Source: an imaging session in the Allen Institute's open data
# Corticothalamic cells answer best to fast drift, and ring at 4 Hz when a slow grating vanishes

When a strong, slowly drifting grating vanished from the screen, the deep visual cortex of this resting mouse usually did not just fall quiet. It dipped, surged and dipped again, four times a second, while the screen showed only grey. Fast gratings drove the same neurons harder and almost never left this ringing behind, though the fastest often set it off as they appeared. Running all but abolished it.

The neurons were corticothalamic cells, which carry the cortex's reply to the thalamus. They have a reputation for near silence. Here most of those detected responded strongly and reliably, and a minority did the reverse and were most active when there was nothing to see.

## The cells and the experiment

Vision reaches the primary visual cortex through relay cells in the thalamus. Pyramidal cells in cortical layer 6 send axons back. They excite relay cells directly and inhibit them by way of the thalamic reticular nucleus, so their net effect can go either way, as shown in the whisker system (Dimwamwa and colleagues, 2024). They also recruit inhibitory neurons that turn down the cortical layers above them (Olsen and colleagues, 2012; Bortone and colleagues, 2014). In anaesthetised mice they fire extremely sparsely and are sharply tuned to orientation (Vélez-Fort and colleagues, 2014).

In this seven-month-old male mouse, the Ntsr1-Cre line placed the fast calcium indicator jGCaMP8s in these cells. A two-photon microscope followed six planes of primary visual cortex, each 400 µm across, 14 times a second for about an hour. Three deep planes held 435 distinct cell bodies. Three planes in layer 1, at 24 to 75 µm, held fine labelled fibres. The deep planes were logged at 402 to 464 µm, which is shallow for layer 6, so the cells' identity rests on the genetic label and not on depth.

The mouse had no task and was free to run on a disc, which it did on 13% of trials. It saw 1,093 gratings of one stripe width drifting in eight directions, each for two seconds with one second of grey between, and 27 blank trials. Two blocks varied contrast from 5 to 80% at a drift rate of 1 Hz, meaning one stripe cycle per second. Two others varied drift rate from 1 to 15 Hz at 80% contrast. Six minutes of grey divided the session in half. Response sizes below are percentage changes in fluorescence, an indirect measure of firing. In signals pooled over many fibres, a large constant background dilutes these percentages.

## Findings

### 1. The end of a slow, strong grating sets off a 4 Hz rhythm

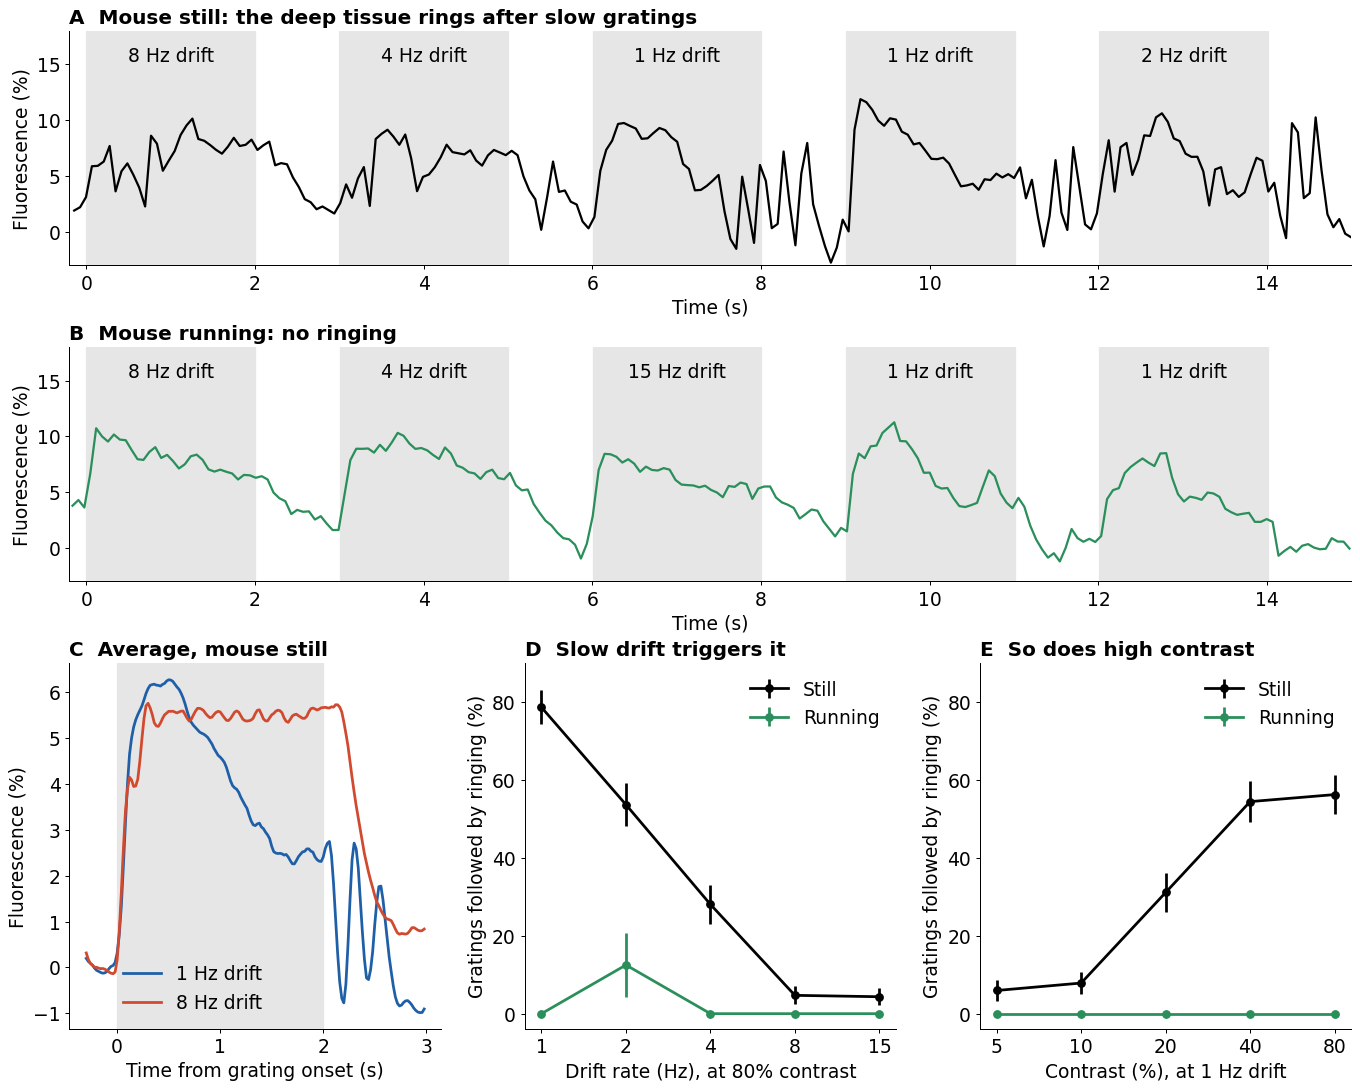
The rhythm was clearest in the neuropil, the mesh of labelled dendrites and axons between the deep cell bodies, where single beats could be seen without averaging (A; shading marks gratings). The session held 659 bouts lasting at least about half a second. Their median frequency was 4.2 Hz, with half of them between 4.0 and 4.4 Hz, and their median length was 0.8 s. All three deep planes beat together.

Stillness alone was not enough to produce it. In the still mouse, bouts filled 22% of the time during the grating blocks but only 2% of the long grey period. The disappearance of a slow grating set the timing of the beats. A brief peak came within a tenth of a second of the grating's end, followed by peaks at 0.31 and 0.56 s and a faint one near 0.8 s (C).

At rest, ringing followed 79% of gratings drifting at 1 Hz, 54% at 2 Hz, 28% at 4 Hz, 5% at 8 Hz and 4% at 15 Hz (D). The same decline appeared in both halves of the session. Contrast mattered too: at 1 Hz, ringing followed 6% of the faintest gratings and 56% of the strongest (E). The strongest is the same stimulus that gave 79% in the drift-rate blocks. That gap had closed by the second half of the session, so it probably reflects the animal's changing state. No blank trial produced ringing.

Bouts also arose while gratings were on. They filled 15% of the viewing time at 1 Hz, about a quarter at 2 and 4 Hz, 10% at 8 Hz and 29% at 15 Hz. The fastest gratings were a trigger in their own right: their appearance set off precisely timed ringing on 39% of trials, against 4% at 1 Hz. What slow drift specifically favoured was ringing afterwards.

Other work has described a 3 to 5 Hz rhythm in mouse visual cortex that visual stimuli can evoke (Einstein and colleagues, 2017), and has tied it to the loop between cortex and thalamus (Nestvogel and McCormick, 2022). This is probably the same rhythm, seen in the loop's descending limb. Familiar stimuli evoke such rhythms readily (Gao and colleagues, 2021), and this mouse's earlier exposure to the gratings is unknown.

Why the end of a slow grating should trigger it is a guess, but the time course gives a clue. At 1 Hz the neuropil response sagged to less than half its peak before the grating ended, and then plunged. At 8 Hz it held steady and subsided smoothly. Thalamic relay cells are known to fire rebound bursts after being hyperpolarised. A loop whose excitation is already fading may be tipped into cycles of inhibition and rebound when the remaining drive is removed. The sag alone is not enough, since it also occurred during running, and the thalamus was not recorded here.

### 2. The rhythm rides on the cells that are responding

The beat was also present in the cell bodies. With the surrounding neuropil signal fully removed, 271 of the 435 cells rose and fell in step with it, and only three went against it.

How strongly a cell took part depended on what was on the screen. Among 222 cells that responded well to slow gratings, the beat was four or more times larger on trials with the cell's preferred direction than on trials at right angles to it, depending on how much neuropil was removed. The difference ran this way in 96% of those cells. Movement of the brain would change a cell's brightness by a similar fraction on both kinds of trial, yet the beat was about 7% of its brightness above the surroundings on the first kind and 1% on the second. The running disc was also motionless for 98% of the time spent in bouts. The beats that came after a grating had ended were faint in individual cell bodies, and are best established for the neuropil.

The rhythm went with a modest loss of response. On 107 trials in which a bout began partway through a grating, the responding cells started out about as strongly as on trials without one. In the grating's second half they were 15% weaker. Their message survived: the direction of motion could be read correctly from the population on all 172 trials dominated by the rhythm.

The likely mechanism is a shared, rhythmic interruption of drive, which can only show itself in a cell that is near or above firing threshold. The thalamus would then receive the same report about orientation, delivered in pulses.

### 3. Running stops the ringing, but does not always raise responses

Slow, strong gratings (1 or 2 Hz, at least 40% contrast) were followed by ringing on 217 of 357 trials when the mouse was still, and on 2 of 52 when it ran (B in the figure above shows a running stretch). Time in the session does not explain this: within the last block, ringing followed 62% of them at rest and none during running. It came back quickly. Ringing followed 32% of the 19 such gratings shown within ten seconds of movement, about 60% in the next twenty seconds, and 66% after more than 100 seconds of rest.

Response size was less consistent. During running in the last block, the median responsive cell answered 20% more strongly than at rest, and 80% of cells increased. Yet during the long run that opened the session, responses were only 66% of their usual size. Running was probably not the cause, because they stayed at 70% when the mouse stopped and reached full size only after about ten minutes. That slow rise could reflect the animal settling or a change in the imaging.

Arousal is known to depolarise thalamic relay cells and take them out of their bursting mode, which could account for the loss of the rhythm, although Einstein and colleagues found their rhythm about as often at high arousal as at low. There was no pupil measurement to separate arousal from running itself, and the comparison rests on three long runs and a few short ones.

### 4. Most cells are driven, sharply tuned and partial to fast drift

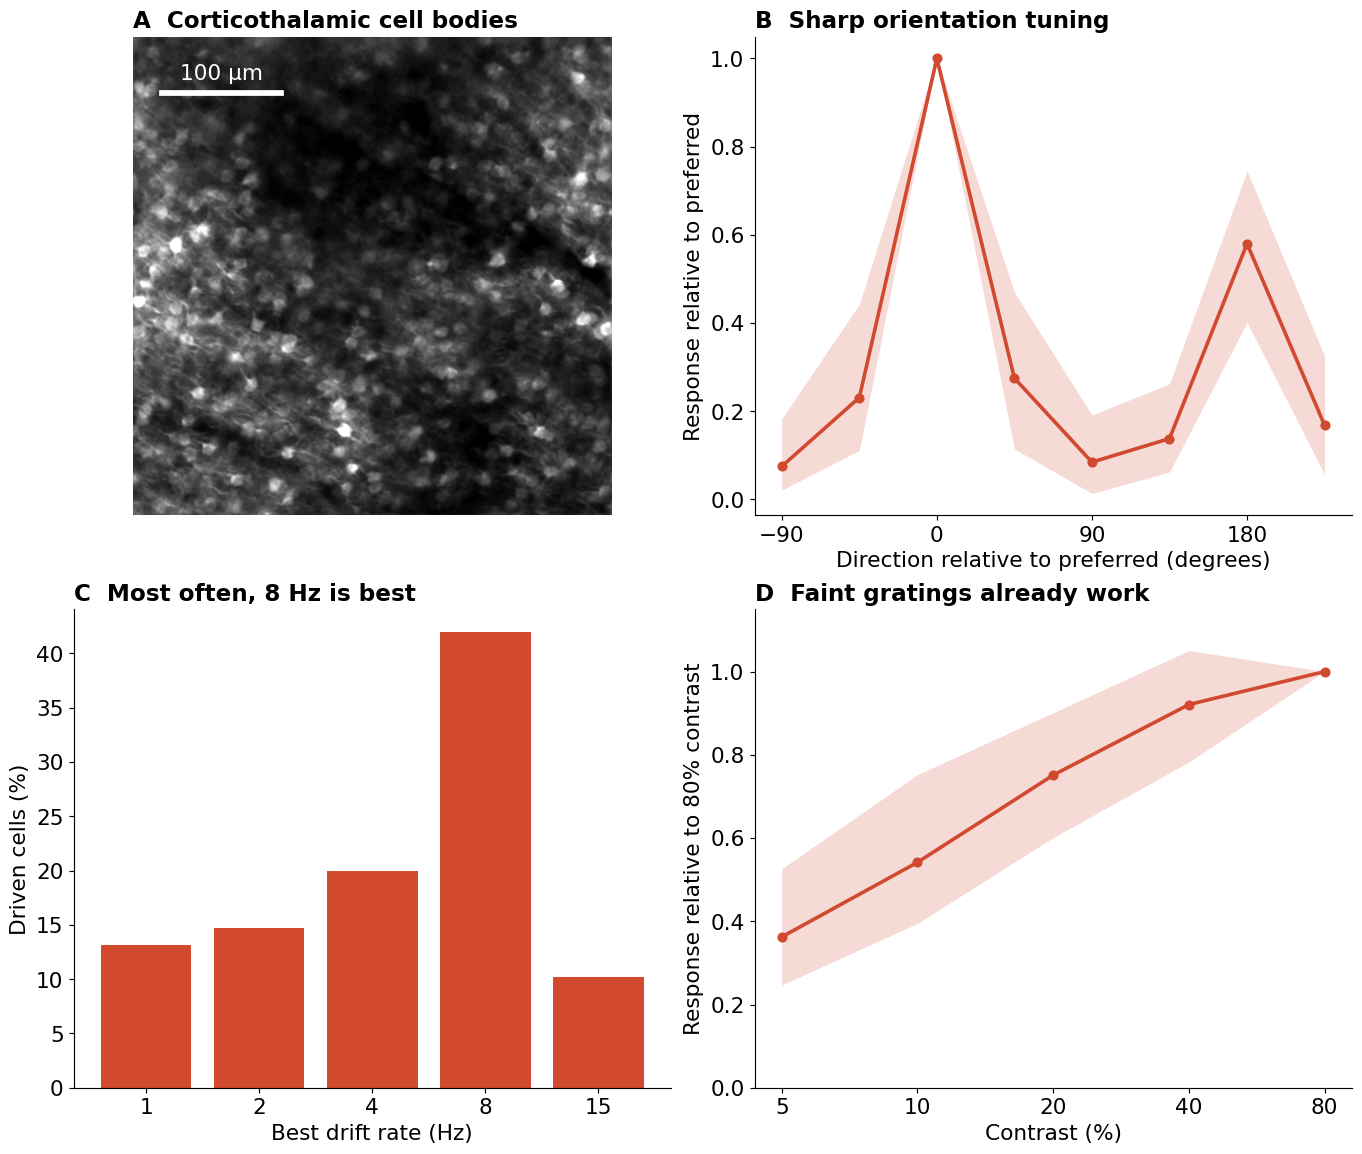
Of the 435 cells, 305 (70%) were clearly driven, brightening by more than 20% to their best grating on trials not used to choose that grating. Their median response was 83%. Their tuning hardly changed between the two halves of the session, with a median correlation of 0.95.

As expected of this cell type, orientation tuning was sharp (B; lines show medians and bands the middle half of cells). The typical cell gave about a quarter of its best response to a grating turned by 45 degrees, and 8% at right angles. Direction mattered less. The reverse direction gave 58%, and 40% of cells favoured one direction by at least two to one.

The preference for fast drift was less expected. The best rate was 8 Hz for 42% of driven cells and 15 Hz for another 10%, while only 13% preferred 1 Hz (C). The whole population responded about 1.7 times as strongly at 8 Hz as at 1 Hz, and this held in the still mouse. The advantage grew from 1.2 times in the first half second to twofold in the last second, as responses to slow drift faded and those to fast drift kept climbing. Tuning for rate was broad, and most cells that preferred fast drift still answered slow drift. For comparison, electrical recordings from the visual cortex of anaesthetised mice found a median optimum of 2.8 Hz, close to the value reported for awake mice (Camillo and colleagues, 2020). Cell type or the difference between calcium and spikes could explain that gap.

The cells were also sensitive. Among those that answered slow gratings, 5% contrast evoked 36% of the response to 80% contrast, and 10% contrast evoked just over half (D). The population's response to a single presentation at 5% contrast was enough to tell which of eight directions had been shown, correctly on 97% of held-out trials where chance is 12.5%.

These cells were therefore quiet in a particular sense: each waited for its own orientation and then responded dependably. A high firing threshold acting on tuned input would produce this, and direct input from the thalamus could supply the sensitivity to fast drift. The 70% is probably an overestimate for the whole cell class, because cells that never fire are harder to see.

### 5. About one cell in eleven works in reverse

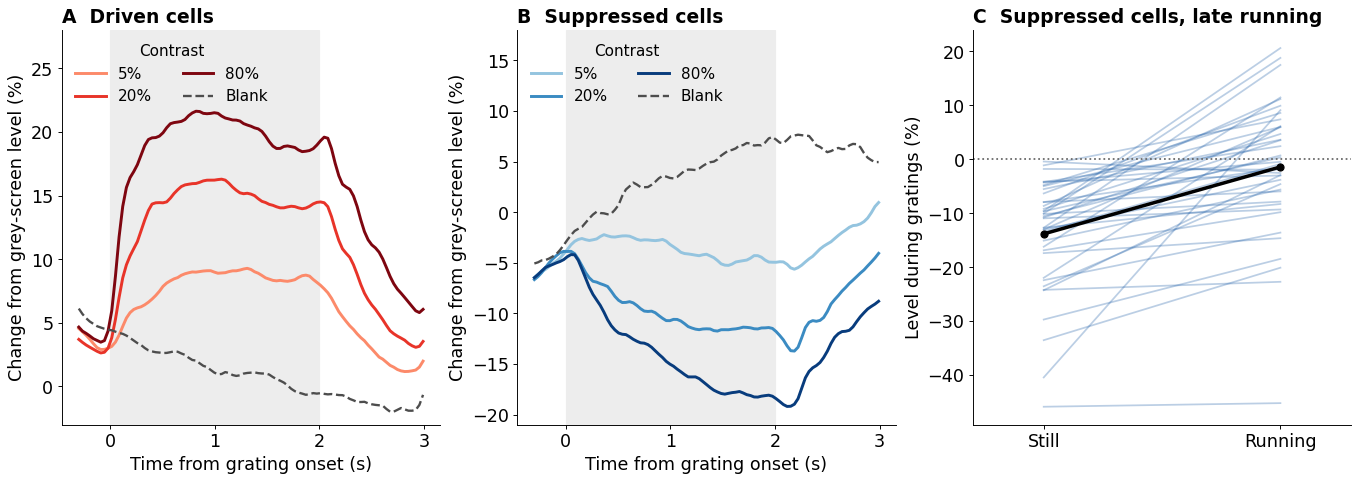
Thirty-nine cells (9%) were less active during gratings than during either the long grey period or blank trials. They were scattered among the driven cells in all three deep planes, and only two belonged to both groups. On a grey screen their activity fluctuated about twice as much as that of driven cells, relative to noise.

Suppression deepened with contrast (B). Their fluorescence lay 4% below its grey-screen level at 5% contrast, 10% below at 20% contrast and 15% below at 80%. When a blank replaced the expected grating, they climbed above that level. Suppression was broad, with 32 of the 39 cells lowered by at least seven of the eight directions. They also recovered faster after fast gratings, regaining 16 percentage points in the following second after 15 Hz drift and only 6 after 1 Hz, when the tissue was usually ringing.

Late in the session, running raised the activity of 37 of the 39 (C). Gratings still pushed them down as far as before, but from a higher starting level. The opening run gave no clear rise.

The exact count is uncertain, because removing the glow of a brightening neuropil can make a silent cell look suppressed. With no such correction 18 cells still qualified, and with the strongest correction 52 did.

Activated and suppressed corticothalamic cells have been reported before (Augustinaite and Kuhn, 2020). A plausible mechanism is that these cells have a steady drive of their own and receive inhibition pooled from neighbours of all orientations. If so, the thalamus receives feedback whether or not there is a pattern in view, from different senders in the two cases.

### 6. Fibres in layer 1 lean towards slow drift

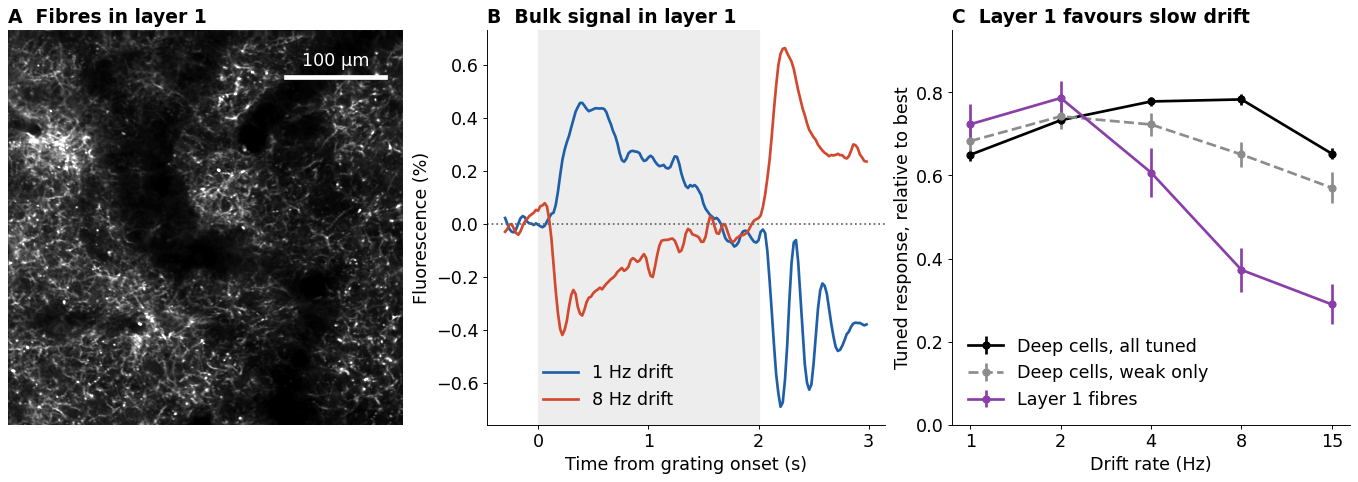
The labelled fibres near the surface are presumably the dendritic tips, and perhaps axons, of corticothalamic cells. They did not simply copy the cell bodies below. Their combined signal rose by about 0.35% at the start of a 1 Hz grating, but fell by about 0.3% at 8 Hz and 0.4% at 15 Hz. It rebounded when a fast grating ended, and rang after a slow one (B). All three surface planes responded less as drift quickened, though the topmost hardly fell below its starting level. The deep neuropil brightened at every rate.

Of 91 small patches of fibres, 29 were clearly tuned to orientation. Twenty-one of these preferred 1 or 2 Hz and only three (10%) preferred 8 or 15 Hz, compared with 45% of deep cells judged in the same way. At 8 Hz the patches gave on average 37% of their best response, and the deep cells 78% (C). Stray light from the deep planes is an unlikely explanation for a preference that the deep cells did not share.

One result weakens the contrast. The fibre responses were small, and deep cells with small responses also preferred fast drift less often, in 27% of cases. The difference between that group and the fibres could be chance. Several patches may also belong to one neuron.

Two guesses remain open. The cells whose dendrites reach layer 1 may be a subtype that prefers slow motion. Alternatively, fast motion may recruit inhibition that keeps spikes from spreading to the dendritic tips. No fibre was traced to its cell body, so the session cannot decide.

### 7. The previous grating and the neighbouring cell matter little

A grating left little mark on the next response. When a cell's preferred direction was shown twice running, the second response, measured over its last second, was 99% of the usual size. Signal lingering from the first grating could conceal a true loss of roughly 8%, so mild adaptation is possible, but strong adaptation is not. Ringing in the gap did not weaken the late response to the next grating either. Nor did it do much to predict more ringing, which followed 64% of slow, strong gratings after a trial that rang and 59% after one that did not.

Position said little about function. Driven cells 15 to 50 µm apart shared a preferred orientation in 28% of pairs, against 26% when positions were shuffled. The slight excess came from pairs within 30 µm (31%), close enough for their signals to mix. Preference for fast drift showed no steady trend across the 62 µm of depth sampled, at 53%, 56% and 46% of driven cells from the top plane to the bottom.

Shared trial-to-trial fluctuations followed tuning more than distance. Their correlation was 0.08 for near neighbours and 0.07 for cells more than 200 µm apart. It was 0.14 for cells with the same preferred orientation and 0.05 for other pairs. More than half of each value came from the whole population's responses growing and shrinking together; without that, they were 0.06 and 0.01. Like-tuned cells may draw on common inputs, but their advantage almost vanished on the grey screen, so it may only reflect their being active on the same trials.

## What this suggests about the feedback

In this one mouse, the corticothalamic population kept what it reported largely separate from how it reported it. Which cells were active depended on the grating's orientation, and that pattern withstood low contrast, repetition and the rhythm. Whether and when the activity broke into 4 Hz pulses depended on the drift rate and on whether the animal was at rest.

Because these cells both excite and indirectly inhibit the thalamus, steady and pulsed feedback could affect it quite differently. Whether the cells help to generate the rhythm or only follow it is unknown. Silencing them just as a slow grating disappears, while recording from the thalamus, would test that.

